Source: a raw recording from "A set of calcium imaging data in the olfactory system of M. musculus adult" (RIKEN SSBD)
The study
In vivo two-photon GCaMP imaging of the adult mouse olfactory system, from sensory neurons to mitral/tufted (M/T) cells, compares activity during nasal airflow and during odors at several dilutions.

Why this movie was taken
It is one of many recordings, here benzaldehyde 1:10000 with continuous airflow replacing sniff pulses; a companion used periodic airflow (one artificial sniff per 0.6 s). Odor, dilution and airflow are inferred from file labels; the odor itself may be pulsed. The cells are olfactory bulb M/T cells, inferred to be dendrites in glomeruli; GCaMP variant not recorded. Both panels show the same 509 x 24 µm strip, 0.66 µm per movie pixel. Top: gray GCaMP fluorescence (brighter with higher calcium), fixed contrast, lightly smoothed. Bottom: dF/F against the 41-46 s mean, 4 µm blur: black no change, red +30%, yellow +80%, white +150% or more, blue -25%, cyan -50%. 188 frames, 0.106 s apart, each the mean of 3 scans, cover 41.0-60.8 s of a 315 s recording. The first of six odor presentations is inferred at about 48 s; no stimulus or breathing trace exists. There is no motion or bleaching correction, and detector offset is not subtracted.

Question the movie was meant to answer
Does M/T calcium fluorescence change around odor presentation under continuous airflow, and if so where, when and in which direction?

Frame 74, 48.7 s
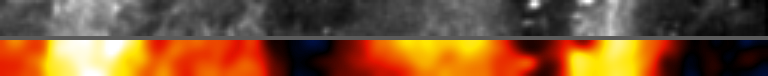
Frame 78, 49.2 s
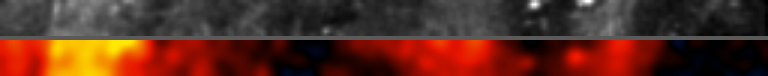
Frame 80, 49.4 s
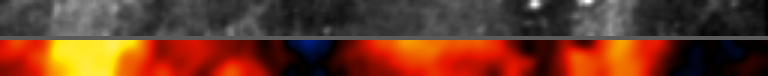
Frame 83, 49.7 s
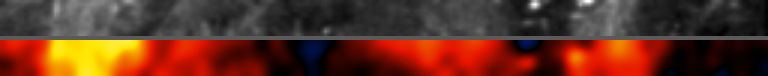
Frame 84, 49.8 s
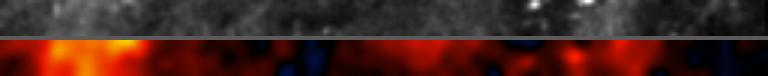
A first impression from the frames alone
Separate domains fire exactly two shared bursts about 0.65 s apart, then no third. Seen: calcium peaks near 48.8 s and again near 49.5 s in all responding domains, within one frame of each other, with no rhythm in the baseline and no later shared burst. Known: sniff cycles normally package bulb input, but artificial sniffs are absent here. Inference: residual breathing during a short odor pulse, pulsed odor delivery, pressure transients at valve opening and closing, or a bulbar rhythm could each yield a pair. A pair that ends abruptly fits a brief input window better than a continuing oscillator. The earlier notes report the same pair in the companion recording with periodic airflow.

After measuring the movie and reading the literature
Two odor bursts without artificial sniffs
In one odor presentation with air labelled as flowing steadily through the nose, several parts of a mouse's smell centre lit up together twice, about two-thirds of a second apart, and then stopped; two short packets of odor are the likeliest but untested cause.

The cause of this double burst cannot be tested here: there is no valve, odor or breathing trace, no blank trial, and only the first of six presentations. One prediction of the favoured account also failed, as given below.

The pattern itself is clear. Mitral and tufted cells carry the bulb's output and usually brighten with each sniff. In this recording, labelled as steady airflow, 46 of 50 responding columns of the strip show two distinct peaks; 14 more do not respond. Columns are adjacent pixels, so they do not count cells. The peaks fall at 48.84 and 49.48 s, a median 0.641 s apart. The strip rises by 152% and 122%, with nothing above 6.4% outside the pair. Small later peaks are as expected from noise, and one later rise near 51.6 s is local. Motion, repeated frames and saturation are not visible causes. Averaging three scans blurs peaks and limits timing to about 0.1 s, but a simulated flat one-second input never became two peaks. The excerpt cannot show whether the pair repeats.

The second map is a scaled copy of the first, and both resemble the odor map of the periodic-airflow movie (r = 0.92-0.99) more than its air-driven map (r = 0.39-0.49). That companion also shows a pair, in 27 of 31 qualifying columns.

I favour two packets of odor at about 55%. Published work makes this ordinary: dendritic signals of these cells follow plume whiffs, the cells follow 2 Hz odor pulses, and steady clean airflow gave no slow rhythm in the rat bulb.

Several measurements go against a simple version. The rises are 0.70-0.76 s apart, whereas equal packets every 0.6 s give 0.605-0.626 s in simulation. Drive in the gap appears negative in 31 of 46 columns at a decay of 0.18 s, though only 7 at 0.12 s, and 30 of 50 columns dip below baseline afterwards. These leave room for inhibition within the bulb. In the companion, second peaks precede the predicted sniff peaks by up to 0.23 s. Breathing also remains possible, although the baseline shows no clear sniff-rate rhythm.

The observation stands for this presentation. The first reader's 'brief input window' fits, but its origin is undecided. The likely source paper could not be read; its Methods may settle the matter. The nearest known result is plume following by these dendrites, and what remains is one unexplained example.

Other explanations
Bulbar dynamics during one constant odor step of about 1 s (onset burst, shared inhibition, rebound), about 18%. For: rise interval too long for a 0.6 s cycle, undershoot in 30 of 50 columns, possibly negative drive in the gap, multiphasic M/T responses to single inhalations reported. Against: shared timing in domains of very different strength; second map copies the first; continuous deodorized flow gave no slow rhythm in rat LFP. Not tested: constant odor step.
Residual breathing gating one odor pulse, about 18%. For: interval plausible for slow breathing (inference); breathing might matter only with odor. Against: no sniff-rate line in the baseline, where the 0.6 s component is 0.006-0.015, versus 0.06-0.35 in the companion; slow terms near 1% exist at 0.55-0.9 Hz. Not tested: breathing trace.
Odor onset and offset, or valve pressure, about 6%. Against: matching maps, unlike the sniff map. Not tested: blank valve trials.
Motion, saturation, splicing or averaging, about 3%. Against: checks.

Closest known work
Nearest: PMC8127944 (opened, passages): widefield GCaMP6f signals from M/T dendrites in glomeruli follow odor plume whiffs. Same: compartment and following of brief odor changes. Differs: awake breathing mice, natural plumes, odor sensor.
PMC9145232 (opened, passages): mouse M/T cells couple to odor pulses at 2 and 20 Hz with air flow held constant by blank valves. Differs: electrophysiology, respiration present, known pulses.
PMC3027679 (opened, passages): rat, continuous deodorized nasal airflow gives no slow LFP rhythm. Same: no baseline rhythm in steady flow.
PMC3432043 (opened, passages): cites older work that slow patterning was not seen with continuous odor stimulation.
PMC6597857 (opened, passages): M/T responses to one artificial inhalation can be multiphasic.
PMC7378796 (opened, passages): GCaMP6f sniff-locking; cites Iwata 2017.
Left as new: only this instance, a pair under flow labelled continuous, in one presentation; no new mechanism.

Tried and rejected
Equal packets at 0.6 s were simulated and do not reproduce the rise interval. Deconvolution is sensitive to the assumed decay (0.12-0.30 s), so zero drive in the gap is not established. Sniff-template subtraction in the companion gave intervals of 0.32-0.60 s by domain, because sniff and odor signals do not simply add. Bootstrapped frame-level peak times had almost no spread because peaks snap to frames. Counting any later 4 SD peak was too noisy: 33 of 50 columns have one before odor. A first script failed on syntax. Domain latency differences below one frame were not pursued.

